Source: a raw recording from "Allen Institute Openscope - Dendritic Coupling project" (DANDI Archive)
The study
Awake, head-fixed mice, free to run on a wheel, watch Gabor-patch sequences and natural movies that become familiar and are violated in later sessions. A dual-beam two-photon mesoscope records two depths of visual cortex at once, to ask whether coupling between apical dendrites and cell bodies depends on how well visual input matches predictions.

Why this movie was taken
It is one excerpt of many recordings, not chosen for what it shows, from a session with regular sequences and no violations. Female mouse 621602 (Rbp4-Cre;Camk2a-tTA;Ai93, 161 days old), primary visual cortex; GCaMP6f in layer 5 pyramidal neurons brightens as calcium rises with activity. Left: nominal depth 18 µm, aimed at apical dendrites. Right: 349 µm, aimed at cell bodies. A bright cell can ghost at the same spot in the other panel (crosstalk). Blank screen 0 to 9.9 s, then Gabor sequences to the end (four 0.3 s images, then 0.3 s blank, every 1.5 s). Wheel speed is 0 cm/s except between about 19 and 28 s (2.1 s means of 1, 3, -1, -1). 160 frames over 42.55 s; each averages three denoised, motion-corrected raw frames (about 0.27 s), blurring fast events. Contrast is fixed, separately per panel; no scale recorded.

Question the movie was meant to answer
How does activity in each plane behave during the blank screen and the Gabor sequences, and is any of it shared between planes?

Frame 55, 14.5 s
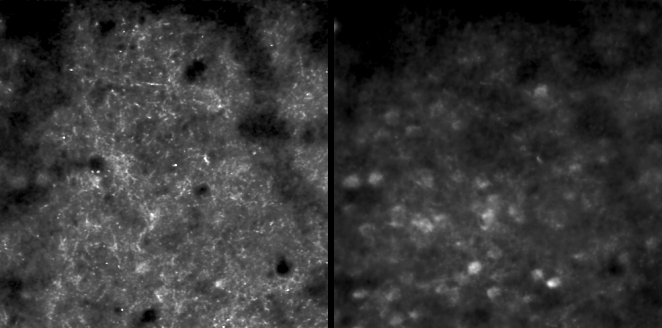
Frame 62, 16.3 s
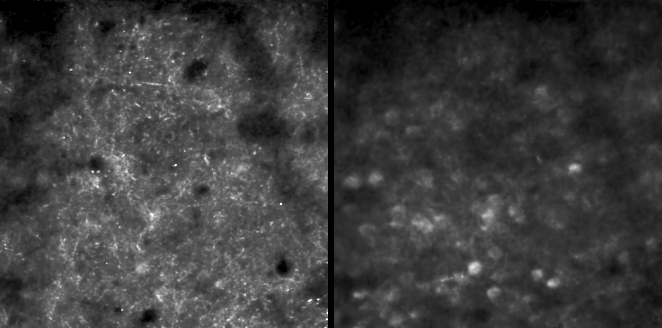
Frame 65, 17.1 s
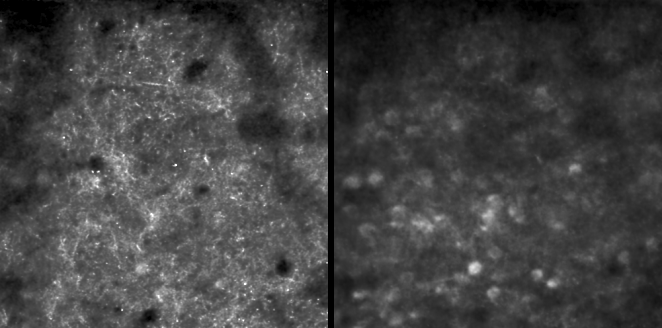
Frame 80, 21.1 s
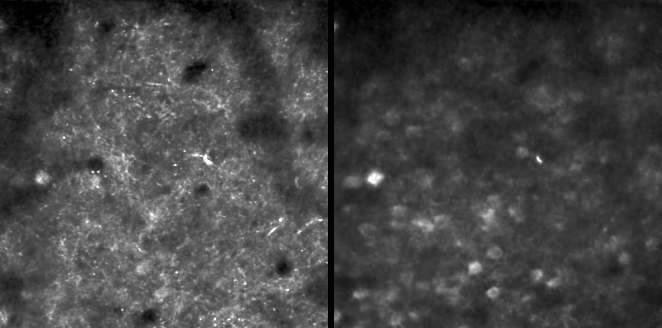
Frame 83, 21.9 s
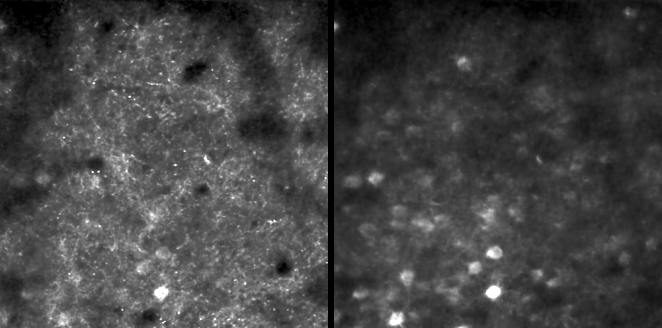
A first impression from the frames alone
The same soma and the same displaced tuft segments ignite together twice, twelve sequences apart, while a smaller rise of that soma leaves the tuft dark. Seen: the four tuft structures light only around 11.2 s and 29.2 s, both times with this soma's strongest flares. They stay dark at 13.7-13.9 s, when the soma rises less at nearly the same phase. Tuft signals vanish within about a second and the soma outlasts them. The 18 s gap equals twelve 1.5 s sequences, so both bursts fall late in a sequence. The segments lie away from the soma's ghost, so simple crosstalk is unlikely. Inference: one neuron whose tuft is engaged only above a burst-strength threshold, by a backpropagating burst or a dendritic calcium spike. This is the best candidate for real soma-tuft sharing, but it rests on two events and an untraced path.

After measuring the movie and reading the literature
Strong cell flares twice lit the same dendrites
In a mouse's visual cortex, one deep cell flared strongly twice, 18 seconds apart, and the same four bits of dendrite near the brain surface, off to one side, lit up both times, as if they were parts of that cell, though two events and no tracing cannot prove it.

What counts against the claim comes first. The decisive tests, tracing the trunk and using the whole undenoised session, cannot be run here. The pairing rests on two events: by chance alone, some deep locus among 67 would match both tuft onsets in about 6% of shuffles. In the one small flare, the soma's own ghost in the tuft's panel was nearly missing too, so a dark tuft there is weak evidence.

A layer 5 neuron has its cell body hundreds of micrometres below a tuft of dendrites near the brain surface, and this dataset was made to ask how the two are coupled. The first reader proposed that one deep soma and four displaced pieces of tuft belong together, linked only by strong bursts.

The observation holds. In 2 of 2 strong flares (frames 42 and 109) the same four structures light, 65-105 pixels from the soma's ghost, by 135-190 units above noise of 3. Three have no other event and the fourth only a weak wobble. This soma predicts them at r=0.90-0.95, the next locus at 0.50, and it is the only one of 67 with onsets at both times. They are not crosstalk: they lack equally bright partners in the deep plane and lose half their signal in 0.2-0.5 s, where the true ghost takes 1.2 s. Residual motion is at most 0.35 pixels.

The likeliest explanation is one neuron with an obliquely placed tuft (0.8, inferred). Its mechanism is untested. The soma rises first in the deep panel, but no more than deep cells usually do, and its ghost leads in only one of two flares.

The threshold is not established. The small flare at 13.9 s is truly this soma, and the tuft changes by -3.0 against SD 2.7. Yet the ghost rose +7.5 where about +30 to +38 was expected. Denoising, three-frame averaging, clipping and a supralinear indicator could together turn a graded response into an apparent gate. They could not create four fixed structures that return twice.

In two later movies of this mouse the soma never flared strongly, so the pairing was not retestable. The 18 s gap is twelve sequences and the three flares fall near 1.0 s in the cycle, but strong flares came in 2 of about 21 sequences, so this is only suggestive.

The biology is known. Francioni et al. (PMC6974354) reported that tuft transients are widespread and almost always paired with the soma, while about 40% of somatic events fail to reach the tuft. No paper on this dataset was found. What is left as new is one candidate soma-tuft pair worth tracing.

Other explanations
(1) Another co-active neuron owns the tuft pieces (0.18). For: two events, no tracing, family-wise p=0.063, at least one chance group of three or more displaced loci in 11% of shuffles (neighbours not required), C active once without this soma. Against: four neighbouring structures, one shared time course, next-best visible soma only r=0.50; the true parent could still lie outside the plane.
(2) Crosstalk (below 0.02). Against: displacement, no equally bright partner in the deep plane, decay about three times faster than the real ghost.
(3) Motion or focus (below 0.01). Against: a check.
(4) Tuft-initiated dendritic spike driving the burst (about 0.3). Against: soma rises first in the deep panel. For: that lead is no larger than in typical deep cells, and each frame averages 0.27 s.
(5) The dark tuft in the small rise is processing or indicator, not biology (about 0.55). For: the ghost under-reports the same rise about fivefold. Against: the deep plane, also denoised, shows it clearly.
(6) Locking to a late image of the sequence: post hoc; strong flares in 2 of about 21 sequences.

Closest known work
PMC6974354 (Francioni et al. 2019; passages opened), the nearest: awake mouse V1 layer 5. Same: transients shared by all tuft branches (r about 0.92); 98.6% of dendritic events paired with somatic ones and about 60% of somatic with dendritic; loss depends on amplitude and distance; somatic calcium slower to rise and decay. Differs: sparse labelling, reconstructed cells, planes 170 um apart imaged semi-simultaneously; here dense labelling, simultaneous planes nominally about 330 um apart, untraced. Left as new: only a candidate pair in this dataset.
Beaulieu-Laroche et al. 2019 (not opened; as cited): 73.4% of somatic GCaMP6f events paired with dendritic ones.
PMC10860604 (passages opened): similar stimulus, but somata and dendrites not from the same neurons; calls for simultaneous multiplane imaging.
PMC10192216 (passages opened): its dataset; the opened passage concerns correlated dendritic ROIs, no soma-tuft pairs.
PMC3693071 (listing only): critical spike frequency for dendritic calcium spikes.

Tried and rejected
- Crosstalk for A-D: rejected.
- Motion: the first check returned only zeros and had no control; redone with an imposed shift (a check failed on a software option).
- A neighbour causing the small rise: shape correlation 0.74 by simple subtraction, 0.94 with the decay interpolated, so it is the same soma.
- My earlier reading that the small rise beats a proportional tuft by more than 5 SD: withdrawn, because the ghost shows the left plane under-reports that rise.
- My earlier reading that the soma's lead is special: withdrawn after comparison with 110 deep events. The tuft onset is merely sharp (0.07, 0.06 against a left-panel median of 0.28).
- Census of displaced pairs: loosely 18 matches against 2.4 in shuffles, but neighbouring loci are not independent; the stricter form finds chance groups in 11% of shuffles here and 80% in rec_15985096. Not relied on.
- C at +3 days (rec_15983509, frame 118): A, B, D dark and a strong soma near (253,162) active; probably another cell's process.

